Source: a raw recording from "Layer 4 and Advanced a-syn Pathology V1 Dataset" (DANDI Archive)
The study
Alpha-synuclein preformed fibrils (PFFs), which seed Lewy-like aggregates, were injected into mouse primary visual cortex (V1), and neuronal calcium was imaged there in vivo. The collection follows layer 4 activity 3-6 months after injection (Scnn1a-Cre:GCaMP8s mice) and activity at advanced pathology (Thy1-jRGECO1a mice, 11-13 months).

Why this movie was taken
It is one of many runs, not chosen for its content. Live mouse 1270, 4 months after injection; whether it received fibrils or was a control is not stated. The run is labelled DG, read as drifting gratings; stimulus times are not stored. Two-photon imaging of GCaMP8s, targeted mainly to layer 4 excitatory neurons, brighter when they fire; it does not label aggregates. Left: fluorescence, fixed contrast. Right: same field, dF/F above each pixel's 30th percentile in this clip, black 0% to white +102%; fine speckle is noise, embossed edges are tissue motion. Raw frames 826-1425 of 1500 at 10 Hz, 4 averaged per frame (0.4 s), 150 frames, 0-59.6 s of clip time, so brief events are blurred. Rigidly aligned, smoothed, downsized; bleaching uncorrected. Scale not recorded; the view may be rotated or mirrored.

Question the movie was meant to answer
Which labelled V1 neurons change in calcium during the visual stimulation run, when, and are any changes shared between cells?

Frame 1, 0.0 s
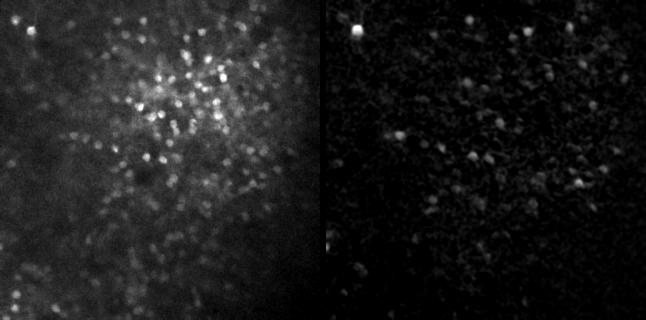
The field holds layer 4 excitatory neurons of mouse V1, the main cortical target of visual input from the thalamus. Thalamic and recurrent excitation makes these cells spike, calcium enters through voltage-gated channels, and GCaMP8s in the cell body brightens before the calcium is pumped back out. Many V1 neurons prefer particular grating orientations or directions, so a drifting grating would be expected to drive a scattered subset that changes with the stimulus. The run probes that pattern; in the wider study, fibril-seeded alpha-synuclein might disturb it through altered synapses or excitability, but this animal's treatment is unknown and aggregates are not labelled.

At this moment activity is sparse. One neuron at the upper left edge is strongly above its own baseline, and roughly a dozen or two scattered somata are modestly raised, including a loose row left of and below the densest cluster. Most cells in that bright cluster show little dF/F, so their high fluorescence probably reflects indicator level, focal depth or illumination more than current firing. The dark gap below the cluster is probably a blood vessel or its shadow. Because the clip starts mid-run, the raised cells may be firing now or still clearing calcium from earlier spikes, and whether they share a stimulus cannot yet be judged.

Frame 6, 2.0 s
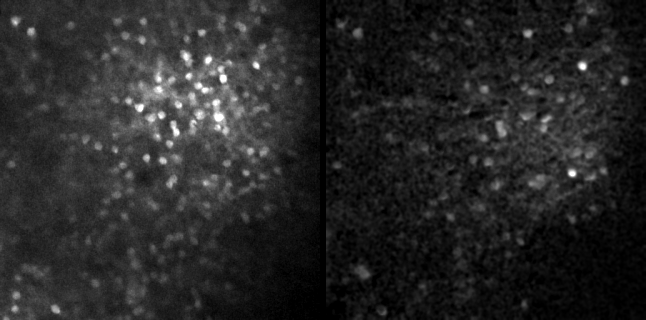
Activity passes from one small set of neurons to another rather than rising everywhere at once. The upper-left neuron loses about half its signal between 0.0 and 2.0 s, slower than calcium clearance alone would allow, so its spiking probably tapered off rather than stopping at once. Meanwhile a neuron beyond the upper right of the dense cluster brightens from 0.4 s and stays strong from 1.2 s to 2.0 s, probably through repeated spikes. A second cell, below and right of the cluster, climbs more gradually and is strongest at 2.0 s. Two touching somata within the cluster peak earlier, near 0.8 s, then weaken, and the loose row on the left fades.

These staggered times could reflect different stimulus preferences or spontaneous firing; without stimulus times, neither can be assigned. By 2.0 s a diffuse rise also surrounds the right-hand cells. It may be shared activity in neuropil, the mesh of dendrites and axons. Slight sideways movement explains the embossed edges in the cluster but would not by itself raise a smooth background; a depth shift could contribute.

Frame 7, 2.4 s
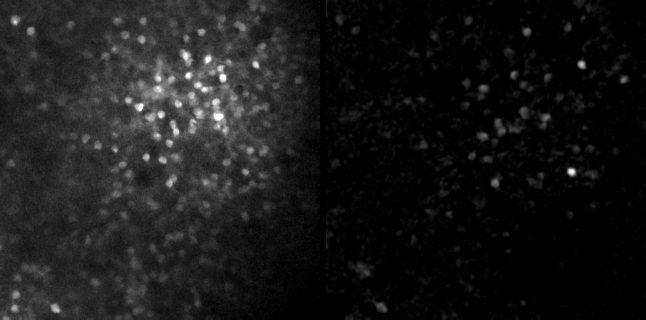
The lower-right neuron keeps its calcium raised while the upper-right one and the shared background fall. The cell below and right of the dense cluster loses only about a quarter of its signal and is now the strongest, so it is probably still spiking or has only just stopped. The cell beyond the cluster's upper right loses nearly half within 0.4 s, as expected if its spiking slowed sharply and calcium clearance began to win. A neuron below the cluster now stands out more clearly, and many cluster somata remain modestly raised, but part of that clarity comes from the darker, sharper surround, so I would not count them as newly recruited.

The diffuse signal drops within 0.4 s across nearly the whole field, even where few cells are labelled. A fall this fast fits GCaMP8s dimming as shared neuropil activity ends, but a shift in depth or in light could also produce it. The embossed edges fade at the same moment; they mark small sideways movement, which would not by itself darken a smooth background.

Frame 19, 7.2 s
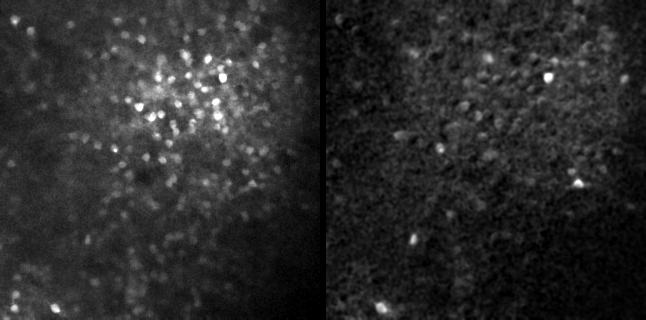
Activity moves to a new set of neurons, while the two earlier leaders wind down. The cell below and right of the cluster dims to a weak signal by 3.6 s, recovers to about 60% above baseline at 4.8 s, then falls again by 5.6 s. GCaMP8s usually decays within about a second after a few spikes, so the recovery probably marks a second bout of firing. Within the cluster, one soma near its top and another on its left side brighten by 5.6 s, then a neuron at its upper right rises at 6.4 s and reaches the top of the display range at 6.8 s, consistent with a run of spikes.

Between 6.8 and 7.2 s a close neighbour of the lower-right cell, modestly raised until then, surges, along with a soma in the left-hand row and two cells far below the cluster. Their near-coincidence may reflect a shared stimulus or state change, but one co-activation cannot show it. Adjacent cells peaking seconds apart would fit mouse V1, where differently tuned neurons intermingle with only weak local clustering (PMC4974656).

The background dips at 3.2 s and rises at 4.8 and 7.2 s; shared neuropil activity is a reasonable reading, while embossed somata at 7.2 s show some movement too.

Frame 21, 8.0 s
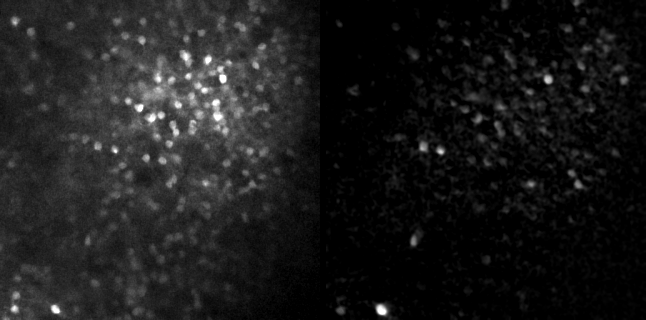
The set of active neurons is turning over again, with cells in the left-hand row gaining calcium as the leaders right of them lose it. The row soma already bright at 7.2 s strengthens by 7.6 s, and its close neighbour, near background at 7.2 s, is already raised at 7.6 s and stronger at 8.0 s. This staggered pair could share an input or similar tuning, but one overlap cannot separate that from chance. The brighter cell far below the cluster also climbs to the top of the display range and stays there, probably through continued spiking.

The cluster's upper-right neuron dims slightly by 7.6 s and clearly by 8.0 s, while the lower-right cell falls over both steps, as expected if spiking slowed and calcium was cleared. The soma near the cluster's top fades too.

The background falls over both steps, even where few cells are labelled, while individual cells still rise. Decaying shared neuropil activity would fit, and these cells clearly do not simply follow it; a shift in depth or light remains possible.

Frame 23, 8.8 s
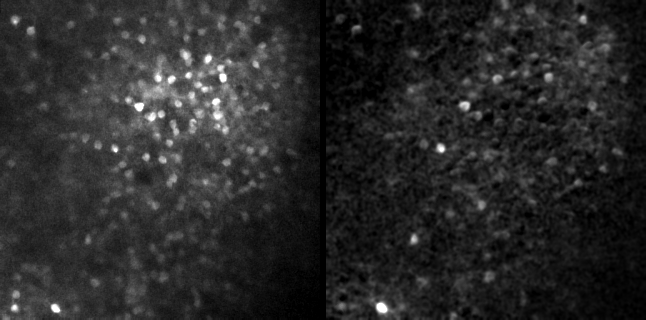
Calcium now rises in neurons on the left of the dense cluster, while the earlier right-hand group keeps winding down. A soma on the cluster's left flank brightens at 8.4 s and is among the strongest by 8.8 s; the stepwise climb fits continued spiking. Its neighbour is only modestly raised, and a soma higher in the cluster becomes clear by 8.8 s. The cluster's upper-right neuron and the lower-right pair fade, as expected if firing slowed and calcium was cleared.

The left-hand row pair now separates: the soma nearer the cluster surges again at 8.8 s, probably with a fresh bout of spikes, while its partner sinks toward background. Their overlap was therefore brief, which weakens the case for a sustained shared drive. The bright cell far below holds its signal, probably through ongoing firing, and a cell beyond the cluster's upper right brightens by 8.8 s.

At 8.8 s the background rises across most of the field. Shared neuropil activity would fit, with small movement shown by dark-edged, embossed somata. A new bright soma near the upper-left corner is therefore only a tentative recruit.

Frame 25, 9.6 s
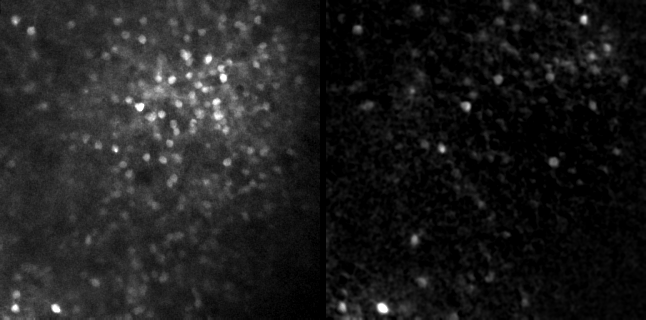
Layer 4 firing now spreads to a few neurons right of the dense cluster, while left-side cells wind down slowly. A soma below and right of the cluster, in the region of the earlier pair, jumps from faint to clearly active by 9.2 s and dims by 9.6 s, consistent with a short burst followed by calcium clearance. Another at the cluster's right edge peaks at 9.2 s and fades. Beyond the upper right, one soma becomes one of the strongest in the field at 9.2 s and a small group becomes distinct; they could share input, but one overlap is weak evidence.

The left-flank soma stays raised and the row soma declines gradually, probably because some spiking continues. The cell far below remains strongest, and its neighbour on the far side is also clearly active by 9.6 s, so the two fire together here.

The background drops across the field as embossing fades. Shared neuropil activity ending would fit; sideways movement would not by itself dim a smooth background, though a depth shift could. The tentative upper-left recruit stays modestly raised as a rounder soma in this steadier tissue, making real activity more likely.

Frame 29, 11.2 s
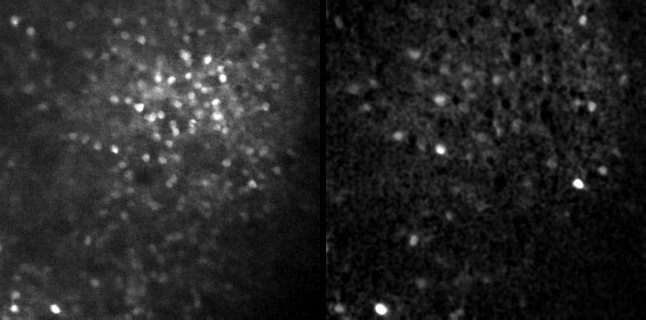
Layer 4 activity turns over again, with neurons on both sides of the dense cluster starting new bouts. The soma below and right of it that surged at 7.2 s has sunk to barely raised at 10.4 s, then climbs to among the strongest by 11.2 s. Two successive steps up suggest sustained spiking, and its return after about 4 s shows that the same cells are re-used.

On the left flank, activity passes between neighbours: one soma rises by 10.4 s and stays raised as the adjacent, previously active soma sinks toward background by 10.8 s. The row soma declines until about 10.4 s, then rebounds strongly by 11.2 s, probably a second bout of firing, so its earlier decline was a lull. Its rebound overlaps with the lower-right rise, as it did at 7.2 s; a shared drive is plausible but two coincidences do not establish it. The far-below cell holds.

The background rises over the labelled upper tissue, this time with dark round somata and less embossing. That is what neuropil activity around quiet cells would look like, although a focal shift could also dim those somata.

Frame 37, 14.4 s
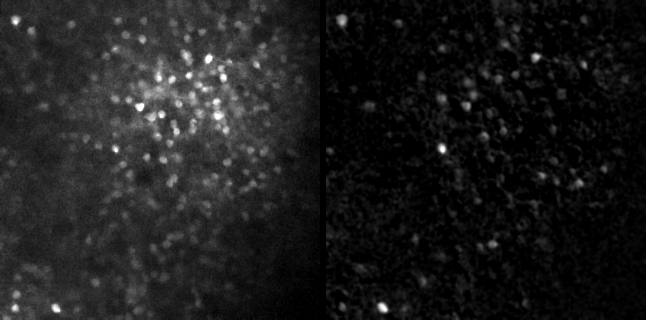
Layer 4 firing is redistributed once more: the lower-right cell runs down while neurons in and around the dense cluster take over. That cell holds through 12.0 s, then declines to about 40% above baseline by 14.4 s, slower than a single GCaMP8s decay, so its spiking probably tapered off.

The row soma weakens until about 13.2 s, then rebounds by 14.0 s and is among the strongest at 14.4 s, consistent with a third bout of firing. The left-flank soma last active near 9 s rises again from 12.4 s, stays strong through 14.0 s, then fades. A soma near the cluster's top is clear by 13.6 s and persists. At the upper left the outer cell of a pair climbs gradually; the brief recruit near 9 s was its inner neighbour. The far-below cell persists.

From about 12.4 to 13.6 s, 25–29 of 127 active sites are raised above their own surroundings together, more than chance alignment of their separate time courses would give. Shared input or a shared state change is therefore a good reading, with the raised background probably part neuropil, though a depth shift could still contribute. The background then falls field-wide.

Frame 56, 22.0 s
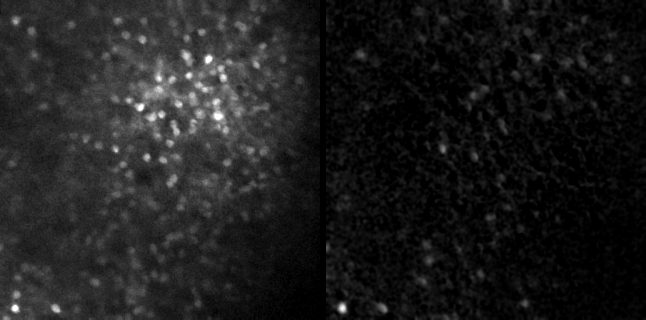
Layer 4 firing passes to neurons well away from the dense cluster, then thins to a near lull by 22.0 s. The far-below cell loses most of its signal by 15.6 s while a neighbour on its far side becomes bright and stays the most persistent, probably through continued or repeated spiking. The upper-left cell also fades. A soma below the cluster jumps up by 15.6 s, holds at 16.8 s, then declines and is no longer prominent by 19.6 s, longer than one brief burst would explain.

Near 16.8 s about 22 scattered somata are modestly raised together as round cells with little embossing, slightly more than chance alignment would give, so shared drive is a good candidate, though this is one episode. Single cells follow: one near the bottom edge at 18.4 s, another at the top edge at 20.4–20.8 s.

The row soma dips by 18.4 s and rebounds from 18.8 s to a peak at 19.2 s, just as the background collapses field-wide, so its rebound probably reflects a further firing bout. It then fades by 22.0 s. The background collapse could reflect falling neuropil activity, or a change in depth or light; the row soma shows that it does not govern individual cells.

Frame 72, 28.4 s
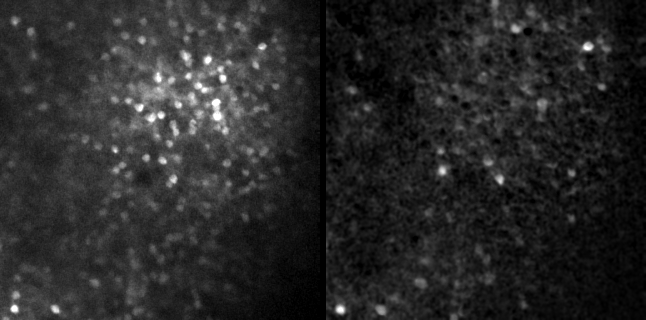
Layer 4 activity leaves its lull through scattered neurons that take turns again. The original far-below cell rebounds strongly from 22.4 s as its far-side neighbour dims but stays raised. It holds through 25.2 s; the neighbour leads from 26.4 s, with the original still about half raised at 27.2 s. Such overlap with changing dominance would fit different tuning, but inhibition or chance could also produce it.

The row soma also flares at 23.2 s, nearly fades by 26.4 s, and returns from 26.8 to 28.0 s, suggesting repeated bouts of spiking. By 28.4 s it is weaker and a close neighbour below it is bright. At 23.6–24.0 s, round somata on both sides of the cluster are active together, making shared drive possible, though this many overlaps can arise by chance; most weaken by 25.2 s. The inner upper-left cell has a short bout near 25.6 s. A soma below the cluster climbs from 27.2 to 28.4 s, when another beyond the upper right becomes strongly active.

The background collapses at 26.8–27.2 s, then rises around dark somata at 28.4 s. Neuropil activity would fit, but a focal shift remains possible.

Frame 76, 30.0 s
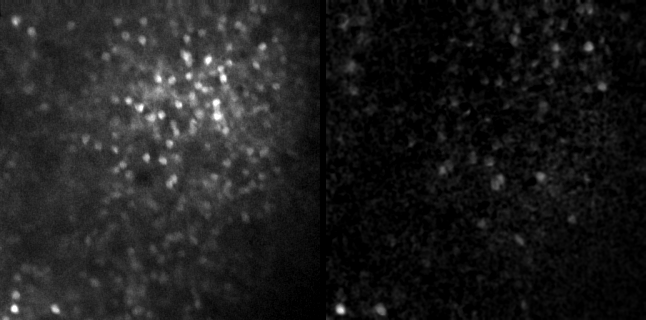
Layer 4 activity winds down toward another lull, but its neurons do not fall silent together. The soma below the dense cluster peaks at 28.8 s, stays strong at 29.2 s, then drops quickly, consistent with a short firing bout that ended and left calcium to be cleared. By 30.0 s two touching somata are faintly visible there; the second may have its own weak activity or have come into view as the tissue shifted. The soma just below the row neuron fades more steadily from 28.4 s, and the cell beyond the upper right declines but remains raised.

As these cells fall, a soma right of the below-cluster cell appears at 29.6 s and persists at 30.0 s, so recruitment continues. The far-side neighbour far below stays strongest, probably through continued spiking. A soma at the cluster's right edge brightens as a crescent at 28.8 s, so movement may explain part of that rise. The background falls steadily field-wide, and a depth shift could exaggerate the final dimming.

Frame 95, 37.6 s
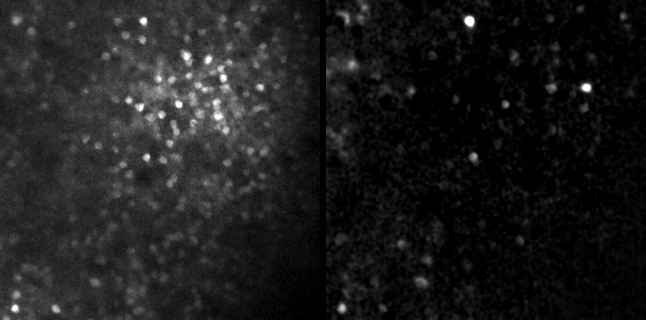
Layer 4 activity passes through a weak, scattered phase, then concentrates in a few strongly active neurons. The cells beyond the upper right fade by 33.6 s, while a blurred soma left of the dense cluster appears abruptly at 31.6 s, declines over about 2 s and is gone by 35.2 s. The inner upper-left cell has short bouts near 30.8 and 33.2 s. A neuron above the cluster jumps at 33.6 s, holds at a middle level until about 35.2 s, then surges to the top of the display range by 36.4 s and stays there at 37.6 s. That two-stage rise suggests a first bout of spikes followed by faster or more sustained firing.

A cluster soma also strengthens from 33.6 to 35.2 s, holds at 36.4 s and weakens by 37.6 s. A soma just above the vessel-like gap and another at the cluster's right edge are both active by 36.4 s, but the first then dims slightly while the second surges. Their onsets could share an input, though different time courses argue against identical drive.

The far-side neighbour far below dips by 31.6–32.4 s and rebounds from 32.8 s, supporting repeated firing bouts. Modest rises on the left at 37.6 s remain tentative because edge-like signals indicate movement.

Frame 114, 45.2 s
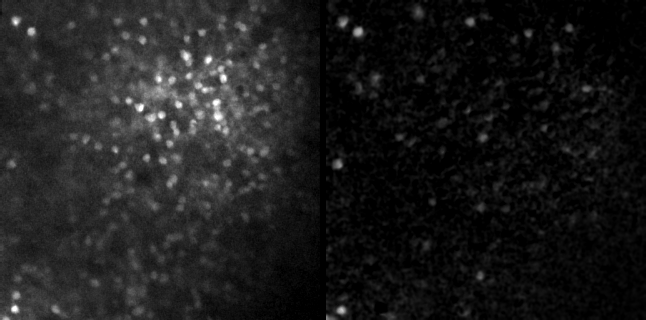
Layer 4 firing passes from the neurons that dominated at 37.6 s to a mostly new, dispersed set, then subsides. The cell at the dense cluster's right edge declines by 40.0 s, while the one above the cluster stays strong through 41.2 s and falls by 42.0–42.4 s. Their different decay times support separate drive, despite overlapping onsets.

The inner cell of the upper-left pair surges at 40.4 s, and its outer neighbour follows about 2 s later, at 42.4 s. Both remain raised at 45.2 s, probably through continued spiking. The far-side neighbour far below dips near 39 s and rebounds by 40.0 s, another firing bout. A soma in the left-hand row, partner of the early row soma, is also active near 40.4–40.8 s. At 42.8 s, a soma at the row's outer end, one below the cluster and two toward the upper right are active together in steady tissue, so shared input is possible, though this many overlaps can arise by chance; all weaken by 45.2 s, after a left-edge cell appears.

Smeared or embossed somata at 40.0 and 44.0 s reflect tissue movement, so I would not count cluster-wide recruitment then.

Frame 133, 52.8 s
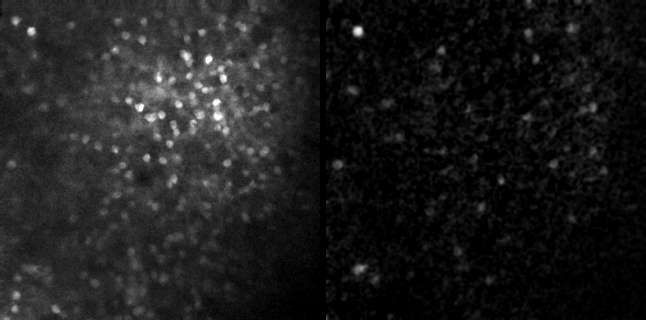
Layer 4 firing continues to turn over through brief, single-cell bouts, now ending with one dominant neuron in the upper-left pair. The outer cell leads at 47.6 s, then sinks to background by 52.8 s as the inner cell rebounds strongly. The swap suggests separate drives despite their earlier overlap. The long-active far-side neighbour far below has fallen silent or nearly so by 47.6 s and does not visibly recover, while a soma near it appears at 52.8 s.

Other neurons take short turns: one well below the dense cluster at 47.6 s, fading by 48.8 s; one at the cluster's lower edge and another farther out at 50.4 s; then one at its lower right and one near its upper right at 51.6 s.

The right flank also shows a diffuse rise at 50.4–51.6 s with round somata and little embossing. Local neuropil activity is plausible, but a similar rise accompanied strong tissue movement at 46.4 s, so a depth shift remains possible.

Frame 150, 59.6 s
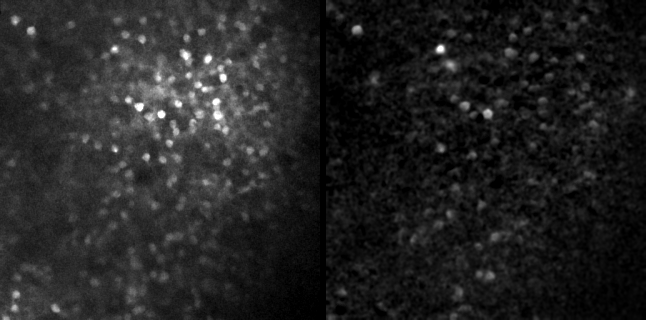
Layer 4 activity moves to the upper-left side of the dense cluster, where neighbouring neurons start firing while earlier ones fade. One soma there stays modestly raised through the background swings, climbs from about 57.6 s and surges at 59.2 s to become the strongest cell at 59.6 s, consistent with accelerating spiking. A blurred neighbour, probably slightly out of focus, rises from 57.2 s and follows part of this climb. Shared local input is plausible, but this is one episode.

Within the cluster, two nearby somata are clearly active as round cells by 59.6 s; their crescents at 58.4 s make the exact onset uncertain. One is the left-flank soma active near 9 and 13 s. The soma that appeared far below at 52.8 s persists until about 57.2 s, then fades by 58.4 s, while a pair near the bottom edge appears. The inner upper-left cell weakens, then partly rebounds at 59.6 s, probably a new firing bout.

The diffuse rise at 54.0 s and field-wide collapse by 54.8–55.2 s could be shared neuropil activity rising and ending, or a change in depth or light. The embossing that follows shows some movement, which would not by itself darken a smooth background.

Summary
Layer 4 excitatory neurons of V1 receive thalamic and recurrent excitation. Their spikes admit calcium, which GCaMP8s reports until the calcium is cleared. Over this minute, strong firing stayed sparse, rarely more than a dozen cells at once, and kept changing hands. An upper-left neuron led at 0.0 s, and cells right of the dense cluster took over by 2.0 s. The left-hand row and a far-below cell were prominent from 7.2 to 14.4 s. Activity thinned near 22.0 s, recovered from 22.4 s, and ebbed again after 30.0 s. A few strongly active cells emerged at 36.4–37.6 s, the upper-left pair from 40.4 s, and neurons at the cluster's upper-left side by 59.6 s. Many signals outlasted a single GCaMP8s decay, which suggests sustained or repeated spiking. The diffuse background also swung repeatedly. These swings did not follow sideways tissue displacement and were weaker on quiet somata than in the neuropil around them, so shared neuropil activity is the better reading for much of them. Changes in depth or light may add to it.

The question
Partly answered. The movie shows which neurons change and when: the inner upper-left cell (0.0, 25.6, 40.4–46, 52, 59.6 s), the row soma (repeated bouts from 7.2 to 28.0 s), the far-below cell (7.2–14.4, 22.4–26 s, weaker to 29.6 s) and its far-side neighbour (dominant from 15.6 s with dips, silent from about 46.4 s), among others. Most strong changes are individual and staggered. Modest shared changes do occur: near 12.4–13.6 s, 25–29 of 127 active sites were raised together, and about 22 near 16.8 s, at or above the level expected from chance alignment. The groups at 24.0 and 42.8 s did not exceed chance. Cell pairs were slightly more correlated than chance overall, though slow focal drift could add to that. Without stimulus times, none can be called a grating response. Without treatment status or aggregate labelling, nothing here bears on alpha-synuclein.

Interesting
1. Neighbouring neurons overlap but change dominance. The far-below cell gave way to its far-side neighbour at 15.6 s and again around 26.4 s, yet both were clearly active together near 9–13 and 23–29 s. The upper-left pair overlapped from 42.4 to about 50 s before the inner cell led at 52 s. Partly different tuning, inhibition or chance could explain this. Confidence is high for the timing, low for any mechanism. Test with stimulus-aligned tuning curves, pairwise correlations against shuffled data, and silencing of local interneurons.

2. The background carries a weak rhythm of about 4 s. It is also present, usually more clearly, in five other grating runs from this dataset, including two from this mouse. It may be the stimulus cycle driving neuropil, which in other V1 recordings responds to gratings more reliably than single cells do (PMC5519560). Confidence is moderate for the rhythm in the other runs, low to moderate here, and low for the cause. Test with stimulus records, a calcium-independent reference channel, and pupil and running records, since low-activity moments could also reflect arousal.

3. About half of the 38 brightest somata rarely rose more than 40% above baseline. They may express more indicator, lie in better focus, or fire steadily enough to raise their own baseline and hide it. Confidence is moderate for the pattern, low for the cause. Test with cell-attached recording, spike inference at full frame rate, or a co-expressed static fluorophore.

